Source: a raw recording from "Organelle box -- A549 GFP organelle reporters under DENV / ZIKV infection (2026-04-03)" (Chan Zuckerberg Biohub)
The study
Live A549 human lung adenocarcinoma cells, each well carrying one GFP-tagged organelle marker, were imaged in 3D every 6 h on a spinning-disk confocal, in two uninfected wells, a dengue-virus well and a Zika-virus well. The collection allows organelles to be compared with and without infection.

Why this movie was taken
It is one uninfected control field (well B1) among 18 control, 8 dengue and 9 Zika fields with this marker. Left panel: GFP-tagged LAMP1, a lysosome marker, in grey. Right panel: the same field in label-free phase, one plane, reconstructed from brightfield. No virus was added to this well. There are 4 frames, at 0, 6, 12 and 18 h after the first; filming began a few hours after virus was added to the infected wells. Scale 0.352 µm per pixel. GFP is a maximum projection that may not span the cells' whole depth, shown at reduced size with gamma 0.7; the brightest parts can saturate. Bleaching, drift and focus are not corrected. Cells can move, divide or detach unseen between frames, and fields of one well may overlap.

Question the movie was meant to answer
In uninfected cells, how are LAMP1 signal and cell shape and number arranged, and do they change over 18 h?

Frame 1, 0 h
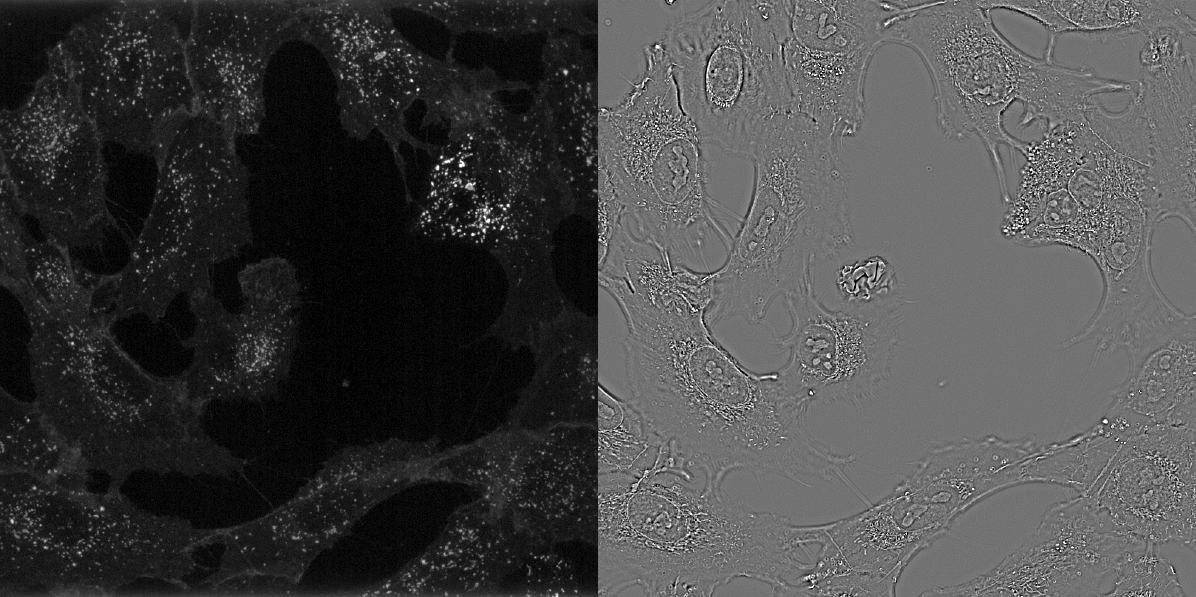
These A549 cells, a human lung adenocarcinoma line, are attached and well spread but cover only about two thirds of the surface. Broad lamellae and thin processes border a large cell-free gap, so there is room to migrate and divide. LAMP1 is a heavily glycosylated protein of the late endosome and lysosome membrane. It reaches lysosomes from the Golgi, either directly or via the plasma membrane and endocytosis (PMC11809577). Lysosomes digest endocytosed and autophagic cargo, and motors carry them along microtubules between the cell centre and periphery.

Here GFP-LAMP1 marks many separate puncta in nearly every cell, densest around nuclei that are visible in phase and more than twofold sparser toward the lamellae. A fainter haze outlines cell edges and fine fibres, probably tagged protein at the plasma membrane. At the gap's upper right margin far brighter, larger puncta surround a nucleus that abuts a second one, so this cell may be binucleate. Phase shows it packed with granules; higher expression, lysosome enlargement or stress could each explain this. A compact, wrinkled body at the edge of a cell in the gap coincides with a lobe of that cell carrying diffuse signal but few puncta, so it is more likely a folded lamella than a separate dying cell.

With no virus added, the series tests how much lysosome arrangement, cell shape and number drift on their own, the baseline for judging dengue or Zika effects.

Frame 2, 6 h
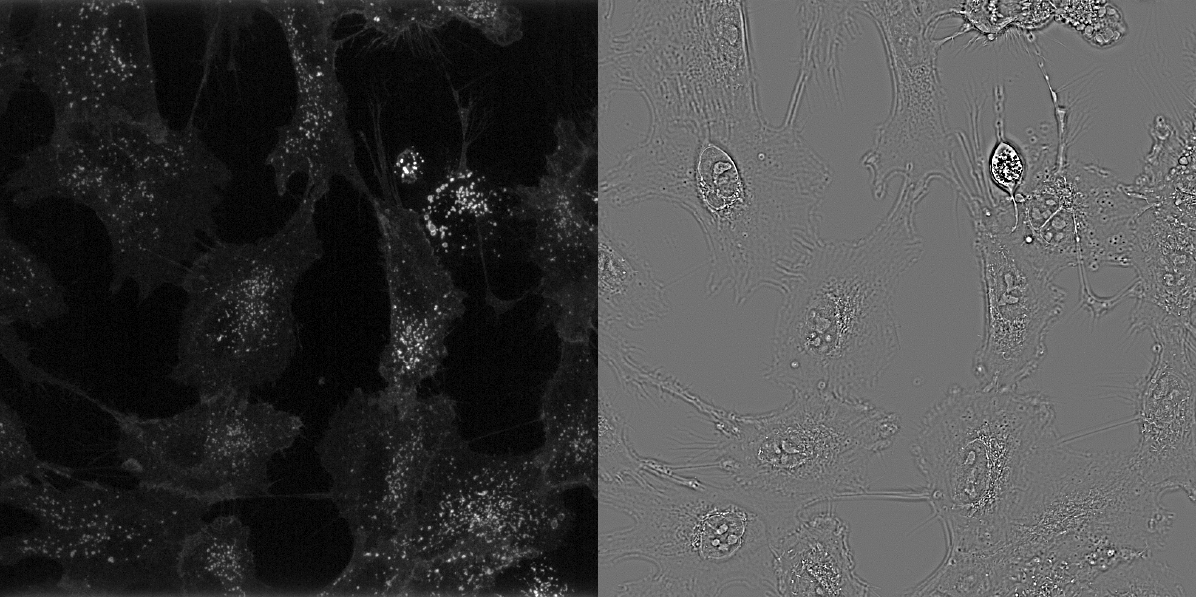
The cells have rearranged extensively without virus: several now occupy the former large gap, breaking it into smaller spaces, while regions above and along the left that were covered at 0 h are bare. Covered area fell slightly, from about 68 to 63%, so this is redistribution rather than net spreading. A speck in the gap shifted only about 8 µm, too little for field drift alone to explain it. Crawling by actin-driven lamellae with rear retraction probably accounts for most of it, as thin fibres trail from cell edges, but six hours is too long to follow most cells or rule out division. At the upper margin a thick, vesicle-filled cell with a large bleb has pulled back, leaving fibres on the bare surface; retraction, stress or division could give this shape. LAMP1 puncta still cluster near nuclei in most cells, so lysosome layout largely persists through the movement.

The bright cell, or one like it in the same place, now has a few ring-shaped LAMP1 profiles, roughly 1.5 to 2 µm across, as expected for swollen lysosomes with label on the limiting membrane. This favours enlargement, perhaps with higher expression. Beside it sits a compact, refractile body with bright puncta and thin processes, smaller than many nearby nuclei, possibly a dying cell or a shed fragment.

The wrinkled body is gone and the cell beneath appears more broadly spread, which fits an unfolded lamella, though detachment remains possible.

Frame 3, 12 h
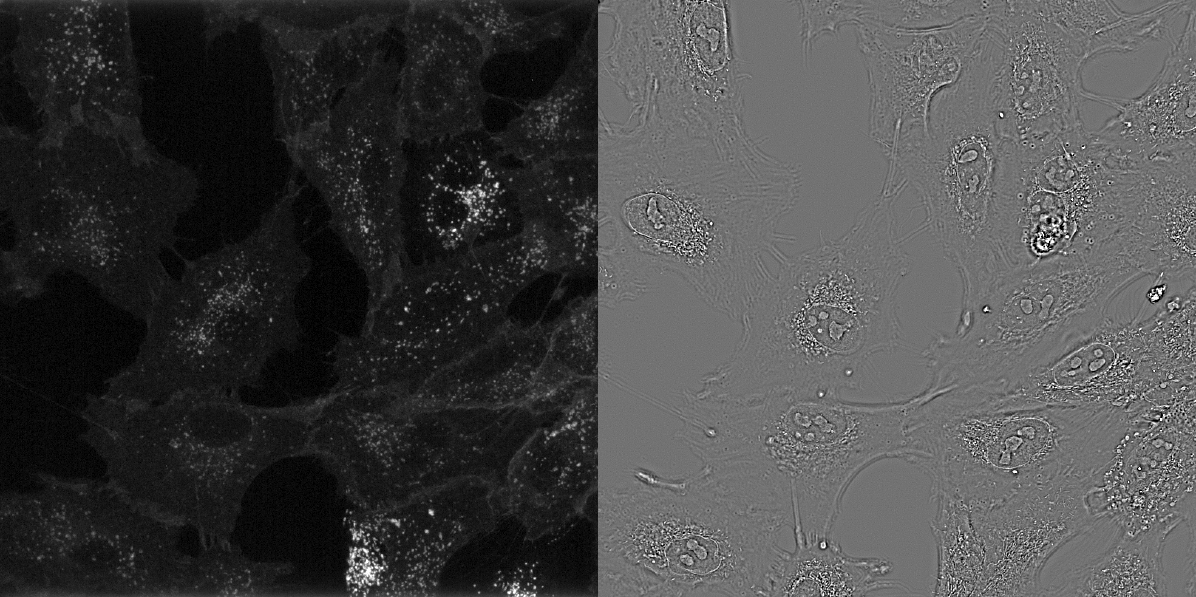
The cells have closed up much of the right-hand side: cover there rises from about 60 to 86%, and spread, touching or overlapping cells now fill most of the open spaces of 6 h. The left side changes little and keeps a large bare space, so the filling is local. More nuclei are visible in phase, partly because this plane is sharper, and without mitotic figures I cannot separate division from cells crawling in. The GFP-LAMP1 haze now traces many contacts, as expected where tagged plasma membranes meet or overlap.

Most cells keep lysosomes around the nucleus, though some in the newly covered area carry sparser, scattered puncta. At the lower edge, one cell packs very bright puncta against its border with a gap, showing how strongly lysosome abundance or expression varies without virus.

A strongly labelled cell remains near the earlier one's position, probably the same cell. It has two touching nuclei, with its densest lysosomes beside their junction, so it is probably binucleate, although two overlapping cells are not excluded. The compact body beside it is gone, and a refractile inclusion about 12 µm across, with LAMP1 puncta over and around it, now overlaps one of the nuclei. Engulfment of that body is possible, but so are detachment and a separate vacuole or overlying debris.

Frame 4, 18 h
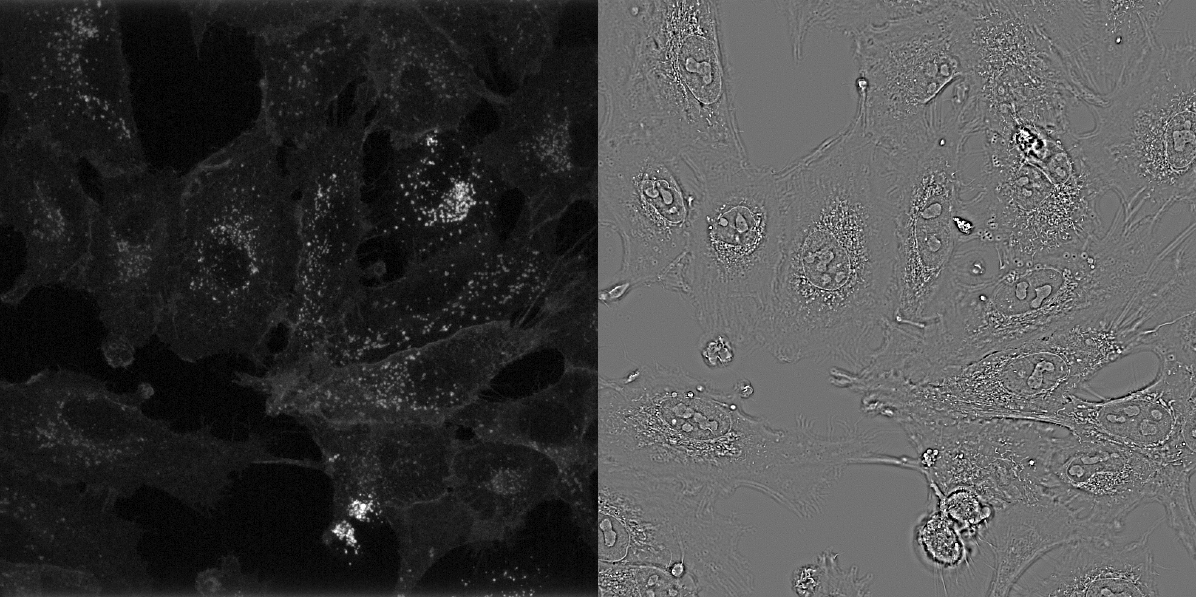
A very bright cell has probably just divided: near the lower-edge position of the LAMP1-packed spread cell at 12 h, two similar-sized, rounded, refractile cells, roughly 15 µm across, now touch amid fine retraction fibres, each holding a dense, bright lysosome cluster. Daughters inherit lysosomes from the mother, and before respreading the organelles have little room to disperse. The two clusters split the signal about 56 to 44, near an equal share, although some points are saturated. Mitosis itself fell between frames and one cell is blebbed, so two neighbours rounding up under stress remains possible. At upper left, two adjacent cells occupy an area where one nucleus was visible at 12 h, either another division or migration.

Cells have also moved apart below the centre. The bridging sheet is gone, leaving a wide gap crossed by one taut process, probably a retraction fibre, while cells above have closed ranks and much of the left margin has refilled. One cell above now has puncta ringing its nucleus. Crumpled bodies with diffuse label sit at lamellar edges by the gaps, as one did at 0 h, which supports reading them as folded lamellae.

The long-lived bright cell, still with two touching nuclei, keeps a tight cluster beside them. A refractile inclusion now lies on the side away from that cluster and coincides with LAMP1 puncta, which fits an internal, possibly lysosomal, compartment without proving engulfment.

Thus layout, shape and crowding vary substantially without virus.

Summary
LAMP1 sits in the limiting membranes of late endosomes and lysosomes, which motors distribute along microtubules. Throughout the series, most A549 cells kept many separate puncta around the nucleus and two- to threefold fewer in lamellae; faint haze at edges and contacts probably marks plasma membrane. Cell layout changed far more. At 0 h cells bordered a large gap. By 6 h several occupied it, while formerly covered areas were bare; crawling probably dominated, since a speck in the gap shifted only about 8 µm. By 12 h the right side had largely closed while the left kept a large bare space. By 18 h cells had separated below the centre, leaving a taut process across a new gap, and much of the left margin had refilled.

An exceptionally bright cell persisted in roughly one place. Two abutting nuclei mark it from start to end, so it is probably one binucleate cell, with a few ring-shaped profiles at 6 h and a tight cluster at 12 and 18 h. At 18 h two touching rounded cells held dense LAMP1 clusters near an earlier bright cell, suggesting but not proving division.

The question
Partly answered. All four frames show predominantly perinuclear, punctate LAMP1 in spread cells, with scattered layouts and a few extremely bright cells as normal variation. Covered area went from about 68 to 63, 77 and 80%, without reaching confluence; three other control fields rose to 77, 83 and 96%. Nuclei were fewest at 6 h, when phase was least sharp, similar at 0 and 12 h, and somewhat more numerous at 18 h; entry, exit and hidden nuclei prevent a firm growth estimate. Lysosome layout did not change uniformly, but bright puncta per covered area fell by about 60% over 18 h while the haze fell only about 10%. Bright puncta also fell in the three other control fields, by roughly 20 to 55%, so virus is not needed for such a loss. Spreading, slight defocus, bleaching or altered lysosomal LAMP1 could contribute, and total LAMP1 per cell remains unresolved. Four fields from two wells do not define the control range.

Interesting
1. The long-lived bright cell has intense lysosomes but less surrounding haze than its neighbours, clearest at 12 h where phase shows it spread. Simple overexpression might raise surface label too, so lysosome enlargement or altered trafficking is plausible; two nuclei hint at failed cytokinesis or fusion earlier. Confidence: moderate for the pattern, low for cause. Test with surface versus total LAMP1 staining, GFP quantification, a membrane and DNA label and a pH probe.

2. A compact body beside that cell at 6 h is replaced by a refractile inclusion over one of its nuclei at 12 h; an inclusion of similar size, coinciding with LAMP1 puncta, is present at 18 h. Another control field of the same well also has a refractile inclusion over a cell. Engulfment and lysosomal digestion would fit, as would a vacuole or overlying debris. Confidence: low. Test with minute-scale 3D imaging, membrane dye and cathepsin activity.

3. Bright lysosomes pack against a gap edge at 12 h, then fill two rounded cells nearby at 18 h in roughly equal shares. Division could pass this state to both daughters; a second control field shows a bridged pair of rounded cells, each with LAMP1 puncta. In human neural stem cells some divisions share lysosomes unequally (PMC8836802). Stress could instead round neighbours. Confidence: moderate for division. Test with a DNA label, frequent imaging and lineage tracking.

